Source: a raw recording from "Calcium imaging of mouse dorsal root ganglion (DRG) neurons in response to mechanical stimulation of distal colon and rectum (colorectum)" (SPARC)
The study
Colorectum, spinal nerves and attached DRGs were kept alive in warm Krebs solution. The authors apply mechanical, then chemical stimuli to the colorectum to find which DRG neurons respond and where they lie.

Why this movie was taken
One of many recordings, covering several ganglia, mice and stimuli; not chosen for what it shows. T13 ganglion, male mouse, 25.8 weeks, saline group. The stimulus, read from the file name, is probably graded colorectal distension (steps from 15 to 60 mmHg); onset times are not recorded. VGLUT2 sensory neurons express GCaMP6f (brighter when calcium rises); only a small share of a ganglion's neurons serve the colon. Widefield. Top: fluorescence as deposited, reduced. Bottom: same field, aligned, each spot's rise over its baseline relative to its surroundings (black none, white 4%), lightly smoothed. It hides field-wide changes; focus shifts, movement or debris can light it up, and rings or crescents are probably dust on the optics. 175 frames, about 35 s (timed from this mouse's other recordings), one in 12 kept, so brief events can be missed. Scale not recorded.

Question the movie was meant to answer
Do any neurons in this ganglion change their calcium signal during the recording, and if so, where and when?

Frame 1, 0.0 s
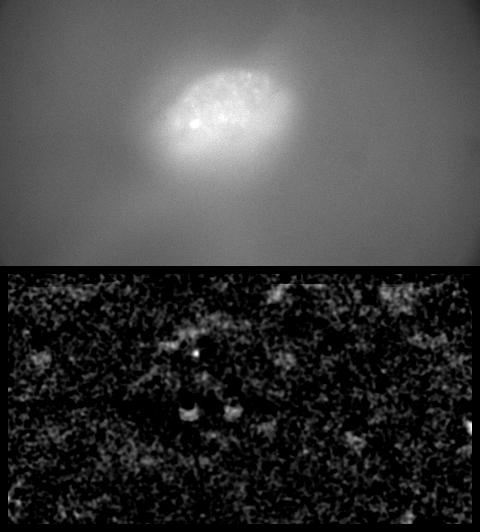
This is a thoracic (T13) ganglion, a cluster of sensory cell bodies. Each neuron sends one axon branch to the periphery and another toward the spinal cord. Colonic afferents reach this level through the splanchnic nerves (cell bodies in T10-L1 ganglia, PMC6288476), and only a small share of the neurons here should serve the colon. Stretch of the gut wall opens mechanically gated channels in their endings, and spikes travel up the axon and past the soma. Spikes that invade the soma open voltage-gated calcium channels, and GCaMP6f brightens. Graded distension, if that is the stimulus, would test which cells fire and at what pressure.

The ganglion is the glowing oval, with small round somata resolved mainly in its upper half; the rest is deeper or out of focus. A few somata are bright at rest, which may reflect high GCaMP expression or resting calcium and is not in itself a sign of firing. The brightest of them shows no clear rise over baseline. One compact, soma-sized spot just inside the ganglion's upper left edge is already above its own baseline, so it is probably a neuron active as recording begins. In two other distension recordings, one of this ganglion and one of an L6 ganglion, the first tissue shift or neuronal response comes near 5 s, so this activity probably precedes distension. The paired crescents lower down are probably dust, and so are the diffuse patches around and beyond the ganglion.

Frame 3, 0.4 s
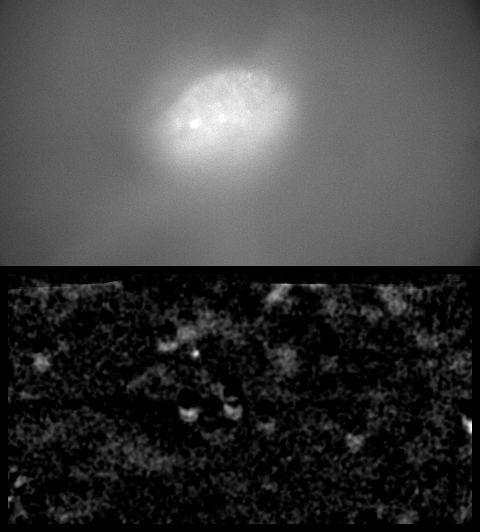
No additional neuron is recruited over this interval. The soma-sized spot inside the ganglion's upper left margin stays above its baseline, perhaps a little weaker by 0.4 s, though the drop is too small to separate from noise. A signal that holds its place for this long is not a single-frame noise spike. If it is a neuron, calcium that entered during earlier spikes is probably still being pumped out and buffered, or low-rate firing is keeping it topped up. GCaMP6f's own decay takes a few tenths of a second or more, so 0.4 s cannot separate these. A small focus offset that brightens one cell also remains possible.

The bright resting somata still show no clear rise of their own. The diffuse band along the upper left edge follows the ganglion's outline more than any one cell, so it is more likely slight movement than firing. Nothing yet looks like a response to distension.

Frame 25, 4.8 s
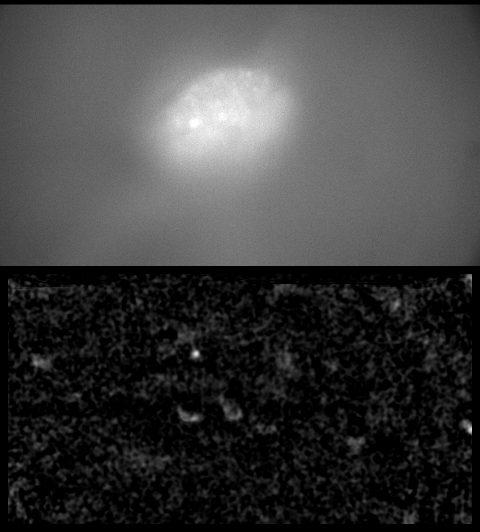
The neuron inside the upper left margin is intermittently active. Its calcium signal holds until about 2.4 s, dips to a third to a half of its level at 3.2 to 3.4 s without quite reaching rest, climbs from 3.6 s and is fully back by 4.6 s. The fall over about a second fits calcium being pumped out and buffered while firing slows or pauses; the recovery would then be renewed spikes reopening voltage-gated calcium channels. The band along the margin and the paired crescents stay steady through the fall and the climb, so a focus change is a poor explanation, which strengthens the earlier reading of a neuron.

At 4.8 s the preparation shifts, and the band and crescents weaken together, as movement and dust would. The neuron had recovered just before this. In another distension recording of this ganglion the tissue shifts at the same moment, and a neuron in an L6 ganglion from another mouse begins to respond soon after 5 s, so the shift probably marks the gut being filled for the first pressure step. On that reading the neuron was firing, pausing and firing again before any distension, which favours ongoing activity over a stretch response. No second soma has clearly joined.

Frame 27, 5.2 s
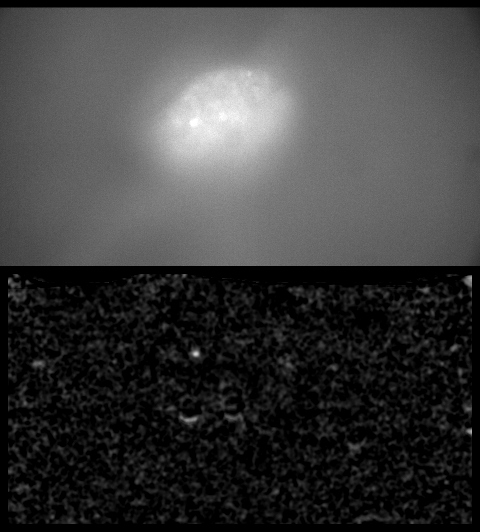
The active neuron inside the upper left margin keeps its calcium high, with no clear rise or fall from 4.8 to 5.2 s. The recovery has therefore levelled off, at least briefly. Renewed spiking may be holding calcium influx level with pumping and buffering, but GCaMP6f is slow enough that an earlier burst could still account for the signal.

The preparation is still moving, and this helps identify the source. The neuron's signal keeps its compact shape and its place among the somata, while the paired crescents slide and thin as the blank border left by motion correction widens. The signal therefore belongs to the tissue, and the crescents very probably to dust on the optics. Its persistence through the movement also makes the recovery less likely to be an artefact of the shift, though a small focus contribution remains possible.

The bright resting somata stay at baseline and no other neuron joins, so there is still no sign of a recruited group.

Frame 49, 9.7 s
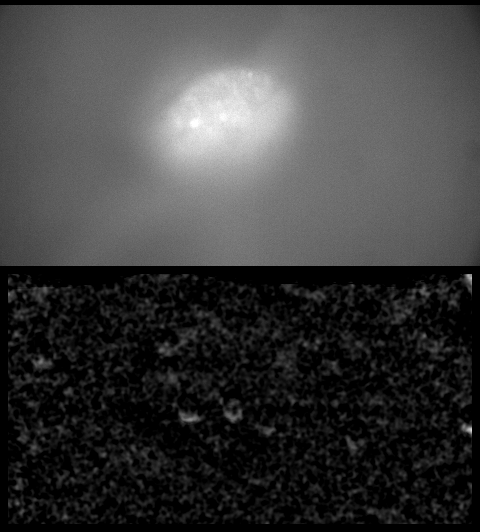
The active neuron inside the upper left margin falls quiet during this interval. Its calcium signal may dip briefly near 5.6 s, is high again at 6.0 s, then falls with a time constant of about 1 s, leaving a faint residue until about 8 s and resting level by 9 s. GCaMP6f in mouse ganglion somata usually returns to baseline within 1 to 2 s of a spike (PMC6513768), so firing probably stopped or became very sparse soon after 6 s. The crescents and the tissue's position hold steady while the signal fades, so movement or loss of focus is unlikely to explain it.

The timing argues against a stretch response. The shift at 4.8 s probably marks the first distension step, yet this neuron was already bright before it and went silent while the tissue stayed displaced. Ongoing, irregular firing explains this better, although inhibition or a changed input to its ending during distension cannot be excluded.

At 9.7 s broad, faint patches appear just outside the ganglion's upper left margin as one crescent closes toward a ring. The tissue has moved partly back, perhaps as pressure is released, and these patches do not cover the neuron, whose own site stays at rest.

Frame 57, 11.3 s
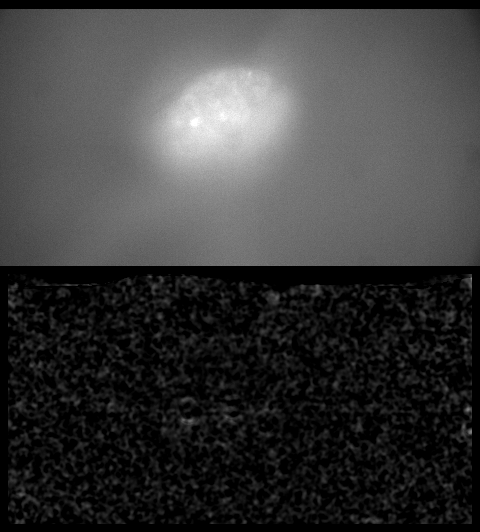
No neuron clearly fires over this interval, and the preparation's movement explains what changes. The patches just outside the ganglion's upper left margin strengthen slightly through about 10.5 s, hold to 10.7 s, weaken at 11.1 s and are gone by 11.3 s. Spots well outside the ganglion and the paired crescents fade with them while the motion-correction border widens, and separate neurons would not be expected to clear their calcium in such step with dust and background. This supports the earlier reading that the patches were not recruited cells.

The tissue lay partly back toward its starting place from about 9.7 to 11.1 s and is now displaced again. Another distension recording of this ganglion moves in the same way at the same times, so this is probably the gap between two pressure steps and the start of the second.

The intermittently active neuron is at rest throughout. The patches lie about three soma widths away, so they did not hide it, and no rise like its earlier ones occurred. A shift at 4.8 s left its signal bright, so movement of this kind does not readily reproduce or erase that signal; this favours real activity then. The bright resting somata show no distension response.

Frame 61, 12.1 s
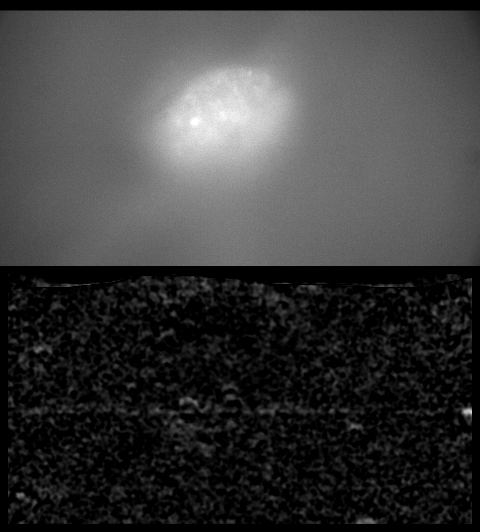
No neuron joins in over this interval, and the intermittently active one stays quiet. Its place inside the upper left margin shows no compact signal from 11.3 to 12.1 s, so calcium there is probably near its resting level and spiking stopped or too sparse to detect. Its silence has now lasted about 4 s since the last trace of its signal near 8 s. This is longer than the earlier pause, and a steadily firing cell would not be expected to stay dark this long. If the shift at about 11.2 s began a second distension step, the step has not driven it.

The preparation is completing that shift. At 11.5 s the paired crescents strengthen on their opposite side together with a faint line crossing the whole field and spots far outside the ganglion, and most then persist or fade slowly. Structures that ignore the ganglion's outline are probably fixed to the camera or optics, so this is not recruitment. The diffuse haze below the crescents has no soma-like shape. The bright somata keep their resting glow, giving no sign of a distension response.

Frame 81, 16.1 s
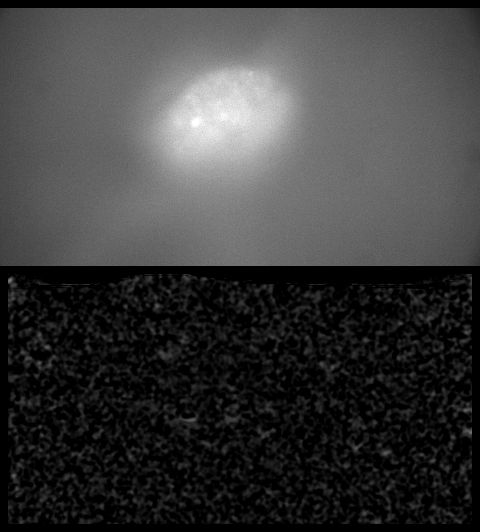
No neuron clearly fires over this interval. The intermittently active cell inside the upper left margin stays near its resting level, extending its quiet spell to about 8 s. At 16.1 s a faint, diffuse patch appears to its left, but about three soma widths away and outside the ganglion's margin, where no sensory somata are expected. It lies where the margin patches appeared in the opening frames and near 10 s, and it comes with a shift, so it is probably dust or displaced background rather than this cell.

Another patch, present from 12.7 to 15.5 s, lies beyond the ganglion's upper right edge, beside what is probably a nerve or root. It is elongated rather than soma-like. By 16.1 s it vanishes together with the line across the field, while the crescents reverse sides. Tissue displacement therefore explains it better than axonal calcium.

The tissue held its new place for almost 5 s, and another recording of this ganglion under the same stimulus does the same, so this was probably a second distension step, ending at about 16.1 s. No soma rose and decayed during it, so a response to that pressure is not seen in the neurons in focus.

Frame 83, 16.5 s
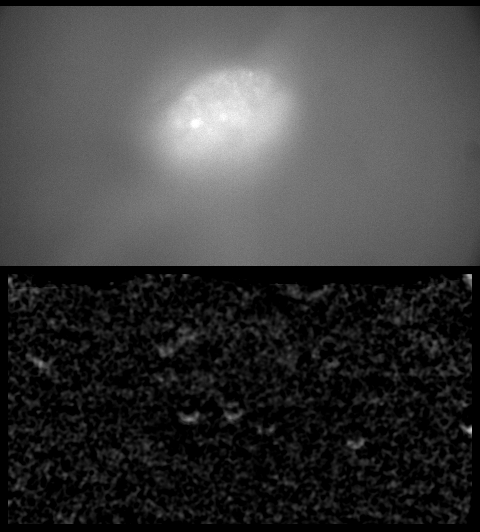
No neuron can be shown to fire over this interval, because the tissue is moving back from its displaced position. The faint patch outside the upper left margin persists, but by 16.3 s it spreads into a slanting band instead of sharpening into a soma. The paired crescents strengthen with it, as do marks far outside the ganglion. Calcium entry in one sensory neuron would not brighten dust and background in step, so the band is better explained by displacement, like the band seen in the opening frames.

The band runs just outside the ganglion's outline. The intermittently active neuron sits inside the margin, about three soma widths from the band's brighter lower end, and its own site stays at rest, so the band neither hides it nor suggests that its spiking has resumed. The bright somata stay at rest and no group is recruited, so a distension response is still not evident.

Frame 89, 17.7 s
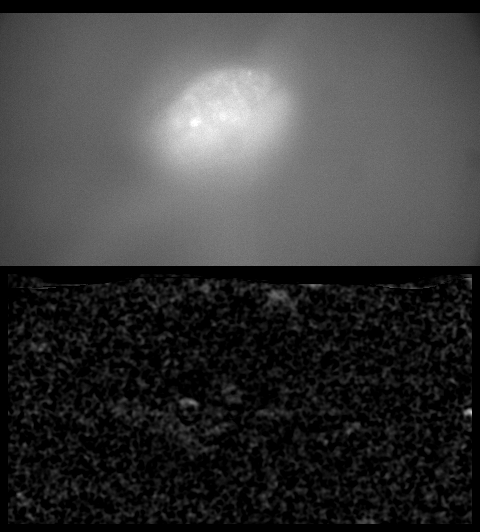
No neuron can be shown to fire here. The tissue rests partly back toward its starting place until about 17.5 s, then is displaced again. The slanting band just outside the ganglion's upper left margin holds to 17.3 s, shrinks by 17.5 s to a small spot at its lower end, and is gone at 17.7 s. That spot lies outside the ganglion and well away from the intermittently active neuron, and its loss within about 0.2 s is much faster than this neuron's earlier declines of about a second, so it does not suggest calcium. The neuron's own site shows no rise above noise.

At 17.7 s the surviving crescent flips sides and a patch reappears beside the probable nerve or root, where one lay until 15.5 s. Its return with the shift strengthens the view that it reflects tissue position, not axonal calcium. Another distension recording of this ganglion shifts at the same moment, so a third pressure step probably begins here. The bright somata show no recruitment.

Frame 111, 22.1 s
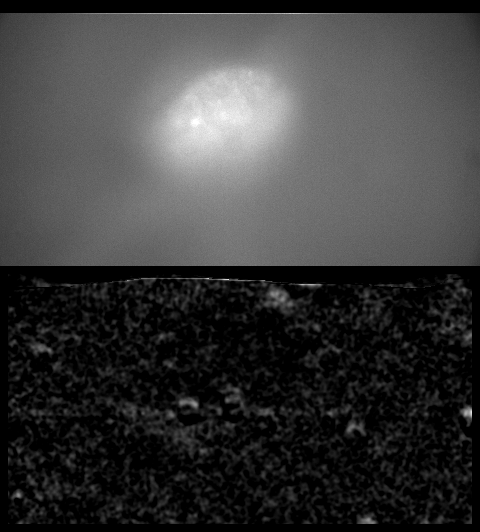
No neuron can be shown to fire over this interval. The ganglion has settled slightly beyond the position it held from about 11.5 to 15.5 s. By 18.5 s the elongated patch beside the probable nerve or root strengthens together with the line across the field, the crescents and marks far outside the ganglion, and most persist to 22.1 s. The recurrence of this whole set again favours displacement over axonal calcium.

Two faint specks near the ganglion's upper left margin, visible from 18.5 to 20.7 s, lie one above and one below the place where the outside patch appears. They look like opposite rims of one piece of dust and are well away from the intermittently active neuron, whose own site shows no comparable rise. That cell has shown no convincing activity for about 14 s.

The displacement is larger than the previous one and, as in the other recording of this ganglion, fits a higher pressure step held for almost 5 s. It recruits no soma that can be resolved. The neuron's activity therefore came mostly before the first probable step and has not returned at higher pressure, which favours irregular ongoing firing over a stretch response. The bright somata remain unrecruited.

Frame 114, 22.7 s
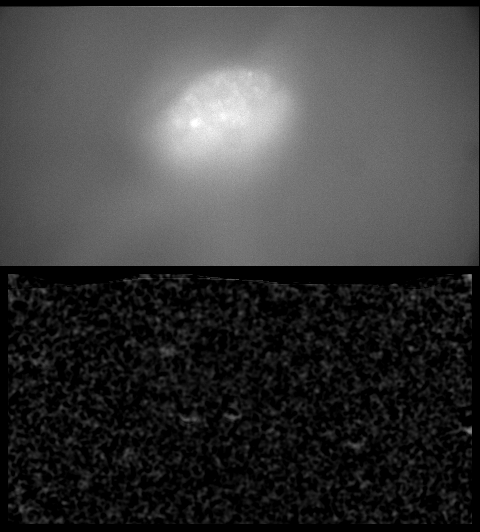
The preparation moves back again here, and no neuron can be shown to fire. Everything holds to 22.3 s, then the patch beside the probable nerve or root, the line across the field and the marks outside the ganglion weaken together at 22.5 s. By 22.7 s most are gone and the crescents have flipped sides. Axons and separate somata would not be expected to clear calcium in step with dust, so displacement remains the better explanation. The resting somata also look slightly crisper at 22.7 s, suggesting that the ganglion's focal depth changed too. After nearly 5 s of displacement, this is probably the release of a third pressure step.

A faint, soma-sized patch appears at 22.7 s outside the ganglion's upper left margin, between the two earlier specks. A similar patch came with the same crescent flip and loss of the line at 16.1 s, and it lies about three soma widths from the intermittently active neuron, so it does not suggest that spiking is resuming. That neuron's site stays at rest. No other soma joins, so a distension response remains unseen.

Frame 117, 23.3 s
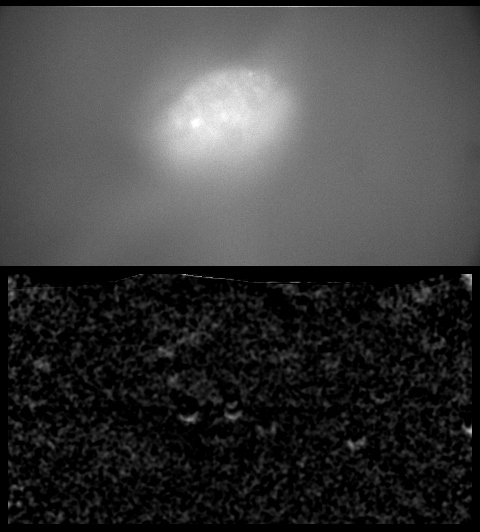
No neuron can be shown to fire over this interval; the preparation rests partly back toward its starting place. The faint patch outside the upper left margin strengthens slightly by 22.9 s, but instead of holding a compact soma shape it stretches by 23.1 s into a slanting band along the ganglion's outline, and is dimmer and more diffuse at 23.3 s. The crescents, including one outside the ganglion, strengthen over the same period, and a spot beyond the ganglion's left side appears at 22.9 s and persists.

The same order, patch then band with brightening dust, was seen from 16.1 to 16.5 s, when the tissue had returned to nearly the same position. Its repetition ties the band to tissue position rather than to spiking. The intermittently active neuron lies inside the margin, clear of the band, and its site stays at rest. The resting somata show no recruitment, so a distension response remains unseen.

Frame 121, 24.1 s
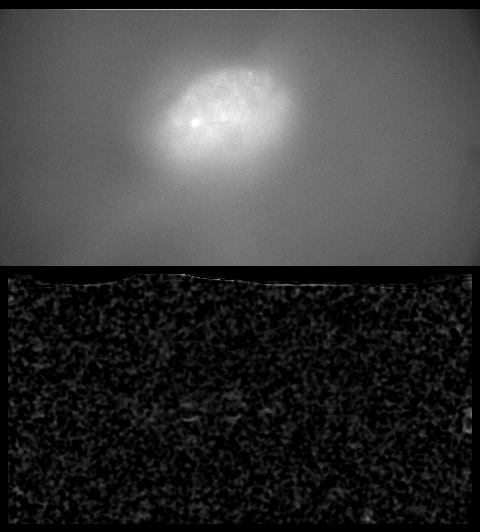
No neuron can be shown to fire here, although the signal briefly looks cellular. By 23.7 s the slanting band along the ganglion's upper left margin has resolved into two adjacent, round, soma-sized spots, which hold at 23.9 s and are gone by 24.1 s. Two neurons firing together could look like this, but both spots lie outside the ganglion's outline, where no somata are expected, and loss within about 0.2 s is faster than this ganglion's earlier calcium declines of about a second. The lower spot also has a dark patch just above it, like the crescents and the spot beyond the ganglion's left side, and all of these fade together as the preparation shifts. Dust or displaced background therefore explains them better.

A round shape is thus weak evidence for a soma here; the case for early firing rests on that neuron's place inside the ganglion and its slower, independent fades. At 24.1 s it shows no rise, the resting somata stay unrecruited, and no distension response is evident.

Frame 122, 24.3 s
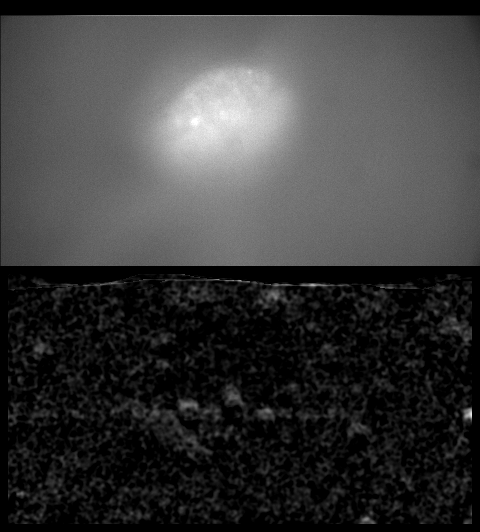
No neuron can be shown to fire here; the preparation has made another, larger shift. Within 0.2 s, three roughly soma-sized patches brighten in the ganglion's middle and lower half, and a slanting band appears along its lower left margin. A distension step that recruited several afferents could look similar, and GCaMP6f can rise this fast, so speed alone does not exclude firing. However, spots far outside the ganglion and the line across the field brighten in the same frame, where no somata are expected. Two of the patches also lie just above the former crescents and have dark areas below them, as displaced dust would.

The band now follows the margin opposite the earlier ones, as the same haze did during the earlier displacements. Another distension recording of this ganglion shifts at the same moment and by a similar amount, so this is probably the gut filling for a fourth, highest pressure step. The intermittently active neuron shows no compact rise, and the brightest resting soma stays near baseline. Only a slow fade, independent of the dust, would suggest recruitment.

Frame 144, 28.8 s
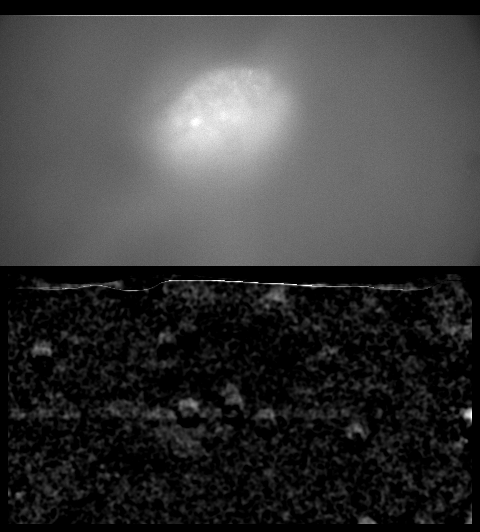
No neuron can be shown to fire over this interval, and the ganglion rests in the position it took at 24.3 s. The three soma-sized patches in its middle and lower half persist to 28.8 s. Sustained distension could keep slowly adapting afferents firing and hold their calcium up, so persistence alone does not exclude recruitment. But spots far outside the ganglion and the line across the field persist alongside them, two of the patches keep sharp dark areas just below, and the same marks appear at the same times in another recording of this ganglion, so displaced dust remains the better explanation. While the tissue stays put, outlasting the shift is a weak test; an independent, slow fade would be needed.

The band along the lower left margin shrinks to a faint haze, probably from slight further settling. A faint speck outside the upper left margin is probably another dust rim. The intermittently active neuron has had no convincing activity since about 8 s, so it does not respond visibly even during what is probably the highest pressure step. The brightest resting soma gives no distension response.

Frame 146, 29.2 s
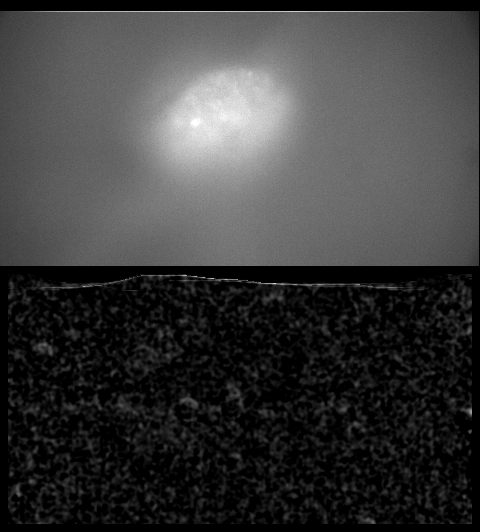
The three patches that might have been recruited afferents now fail the test set at 28.8 s: they do not fade independently. They change little by 29.0 s, then by 29.2 s the one farthest to the right is lost and the other two shrink to thin arcs. The line across the field and most marks far outside the ganglion weaken in the same step. Neurons ending a sustained response would clear calcium over about a second, as the intermittently active cell did earlier, and dust would not follow them. The tissue has therefore probably slid back toward its average position, and the patches were displacement rather than distension-driven firing.

With little displacement signal left, 29.2 s gives one of the clearer views for some time. The intermittently active neuron shows no compact rise, only a diffuse haze near the noise around the upper left margin, so its calcium is probably close to rest. The brightest resting soma keeps its glow without rising above baseline, and no other soma stands out.

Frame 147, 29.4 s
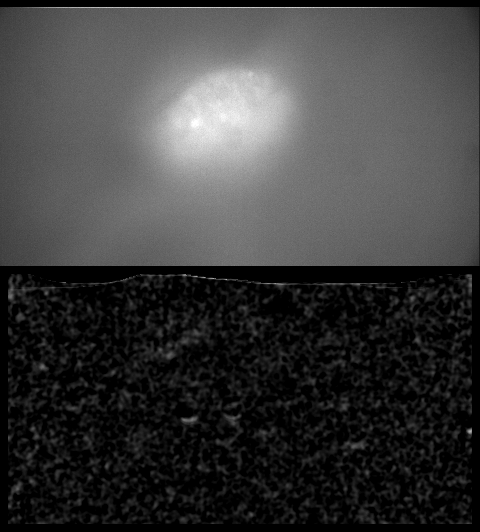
No neuron can be shown to fire in this 0.2 s step; the tissue keeps sliding in the direction it took at 29.2 s and has now passed its average position. The thin arcs left by the paired dust marks flip from their upper to their lower sides, and a faint slanting band returns just outside the ganglion's upper left margin as the resting somata look slightly crisper. The same pairing of flipped crescents with brightening there came around 16 s and 23 s, so tissue position explains it best. Another recording of this ganglion also slides back at this moment, so the fourth pressure step has probably just been released after almost 5 s.

The small brighter speck at the band's lower end lies outside the ganglion, about three soma widths from the intermittently active neuron, and does not suggest that its spikes have resumed. The neuron's own site is at rest, and no soma lights up as the pressure probably falls, so neither an on- nor an off-response is seen.

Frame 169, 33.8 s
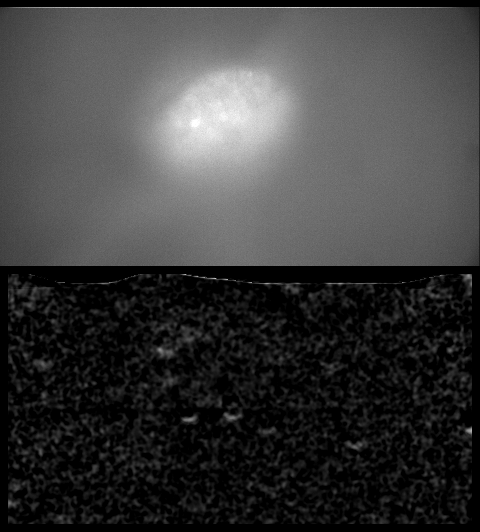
No neuron can be shown to fire over this interval. The speck outside the ganglion's upper left margin is uneven at 30.2 s, stays diffuse from 30.8 to 33.0 s, then becomes more compact and brighter at 33.8 s. It could be mistaken for the intermittently active neuron, but it lies three to four soma widths away and beyond the ganglion's outline, where no sensory soma is expected. The neuron's own site stays at rest throughout, with none of the rise that marked its early bright periods. The paired crescents keep the same side and nearly the same strength, so the tissue held its position, which is close to the one it had from about 5 to 9 s. At that position the neuron was bright at first and then faded, whereas now it is dark, so tissue position alone did not make the early signal.

The brightest resting soma does not rise beyond its small, position-linked changes and no group is recruited. The best evidence for firing is still this cell's slow, independent fades before about 8 s, which mostly preceded or outlasted the first probable distension step rather than following one.

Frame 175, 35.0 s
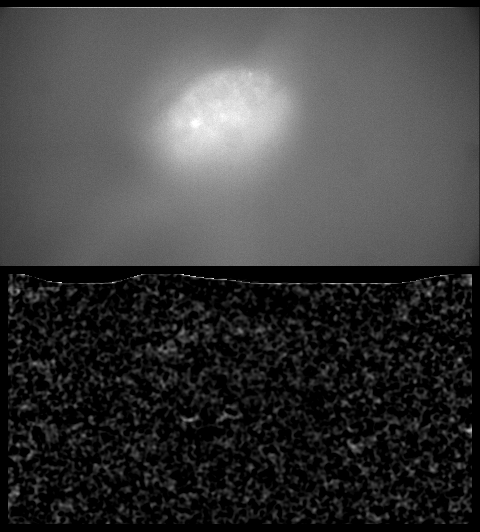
No neuron fires visibly as the recording ends. The speck outside the ganglion's upper left margin persists from 33.8 to 34.8 s and spreads into an uneven, diffuse patch along the outline, with the crescents still on the same side. It is not at the intermittently active neuron, which stays at rest inside the margin, so it is probably dust or displaced background. At 35.0 s the speck is hard to separate from noise that has risen across the whole field.

No other soma joins, and the brightest resting one never clearly rose. Across the movie, one neuron changed its calcium, with bright periods before about 8 s and none after; later changes follow tissue movement. The tissue was displaced four times for almost 5 s each, at about 4.8, 11.2, 17.6 and 24.2 s, by growing amounts and at the same times as in another distension recording of this ganglion, so these were probably the pressure steps. The neuron was bright before the first, fell silent during it and stayed silent through the other three. Irregular ongoing firing therefore fits better than a distension response, though weak or brief responses could have been missed.

